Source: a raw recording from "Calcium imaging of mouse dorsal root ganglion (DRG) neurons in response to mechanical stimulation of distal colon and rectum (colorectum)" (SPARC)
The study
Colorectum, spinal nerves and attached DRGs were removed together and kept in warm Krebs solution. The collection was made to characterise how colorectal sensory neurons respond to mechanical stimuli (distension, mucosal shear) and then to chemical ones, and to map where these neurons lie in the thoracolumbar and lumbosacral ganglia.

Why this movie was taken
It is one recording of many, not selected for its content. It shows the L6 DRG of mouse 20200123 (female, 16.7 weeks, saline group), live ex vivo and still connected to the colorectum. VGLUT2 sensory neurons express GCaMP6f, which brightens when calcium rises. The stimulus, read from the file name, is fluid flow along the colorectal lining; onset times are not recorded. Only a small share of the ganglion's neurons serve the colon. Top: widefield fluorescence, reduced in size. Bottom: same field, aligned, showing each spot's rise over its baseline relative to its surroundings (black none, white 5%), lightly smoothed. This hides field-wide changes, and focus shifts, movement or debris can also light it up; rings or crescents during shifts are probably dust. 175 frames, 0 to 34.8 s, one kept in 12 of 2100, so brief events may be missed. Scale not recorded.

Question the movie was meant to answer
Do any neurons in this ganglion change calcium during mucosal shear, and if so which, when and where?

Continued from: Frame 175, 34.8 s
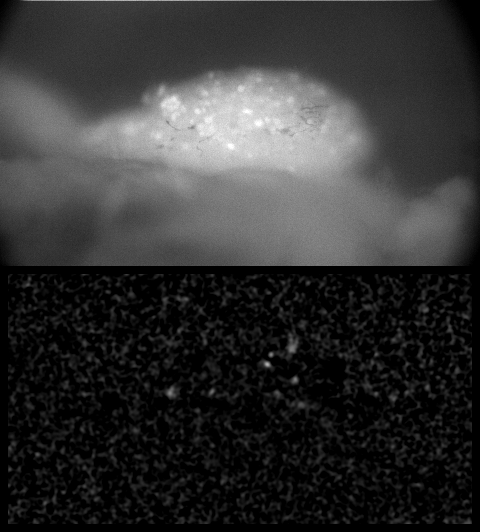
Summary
Colorectal afferents convert mucosal drag into spikes. When spikes invade the L6 soma, calcium enters, and GCaMP6f reports it as a delayed, summed signal that takes 1 to 2 s to recover in DRG somata (PMC6513768). Most neurons here showed no convincing calcium change, but about ten compact somata probably fired at separate times. The central neuron gave short bursts near 2.6, 4.6 and 7.2 s, then the clearest response: climbing from 17.4 s, level at roughly 12% above its local baseline from 18.6 to 20.0 s, and mostly recovered by 23.2 s. A second neuron, toward the upper edge and tapering end, lifted faintly from about 16.8 s, stayed strong from 21.0 to about 30 s and was nearly lost by 34.6 s. An upper neuron toward the rounded end fired near 2.8 s, then built in steps from 18.8 s with peaks near 24.8, 28.4 to 29.4 and 31.6 s. The upper-edge soma rose from 4.8 s, faded by 12.4 s and then fired repeatedly from 14 s on. A soma at the border of the bright cluster rose from 5.2 s, and one between the centre and the strands gave brief, repeated rises from 6.2 s. The ganglion itself jolted slightly at about 4.2 s, settled over the next ten seconds, and shifted the opposite way near 26 s; this explains the broad signals around the strands after the jolt, but not the compact ones.

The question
The movie answers this partly. Yes, neurons changed calcium: certainly the central one (17.4 to 23.2 s), probably the second and upper neurons (from about 19 s), the upper-edge soma (4.8 to 12.4 s and later), the soma at the cluster border (from 5.2 s) and the soma between the centre and the strands (from 6.2 s). They lie in the central to upper part of the ganglion. Flow onset is not recorded, but the jolt at 4.2 s probably marks it: distension recordings of the same ganglion show four displacements of about five seconds, as in the usual pressure protocol, and a second shear recording jolts at the same moment. By that timing the upper-edge and cluster-border somata began within about a second of flow and are the best candidates for a shear response. The central and upper neurons fired before the jolt, and their main trains came about 13 to 15 s after it or later, so spontaneous firing is more likely there. None of this proves that shear drove any cell: the onset is inferred, no neuron is identified as colonic, and a local change in depth could add to signals that begin with the jolt.

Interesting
The upper-edge and cluster-border somata also rose with most pressure steps in a distension recording prepared from the same focal layer. They could be muscular-mucosal afferents, which answer both stimuli and made up 18% of colorectal L6 afferents in earlier work (PMC6513768). Sideways movement is too small to give their rises in this movie, but depth changes were not measured. Confidence is moderate to low; timed, repeated flow with a calcium-insensitive reference, then again after blocking gut-nerve conduction, would test it.

The soma between the centre and the strands stayed silent until 6.2 s, then fired every two to three seconds and later faster. It started about two to three seconds after the jolt here and in a second shear recording. This could be a slowly recruited afferent or an intrinsic rhythm that happened to begin then. Confidence is low; longer baselines before flow would tell.

The neurons that fired are hardly brighter at rest than their surroundings, only a few percent in most cases, whereas the brightest somata stand out by 13 to 19% and stayed steady within about 2%. Responders may have low resting calcium or little indicator, and some bright cells could be calcium-loaded by injury. Confidence is low, since depth also matters; high potassium followed by calcium calibration would test which cells remain excitable.

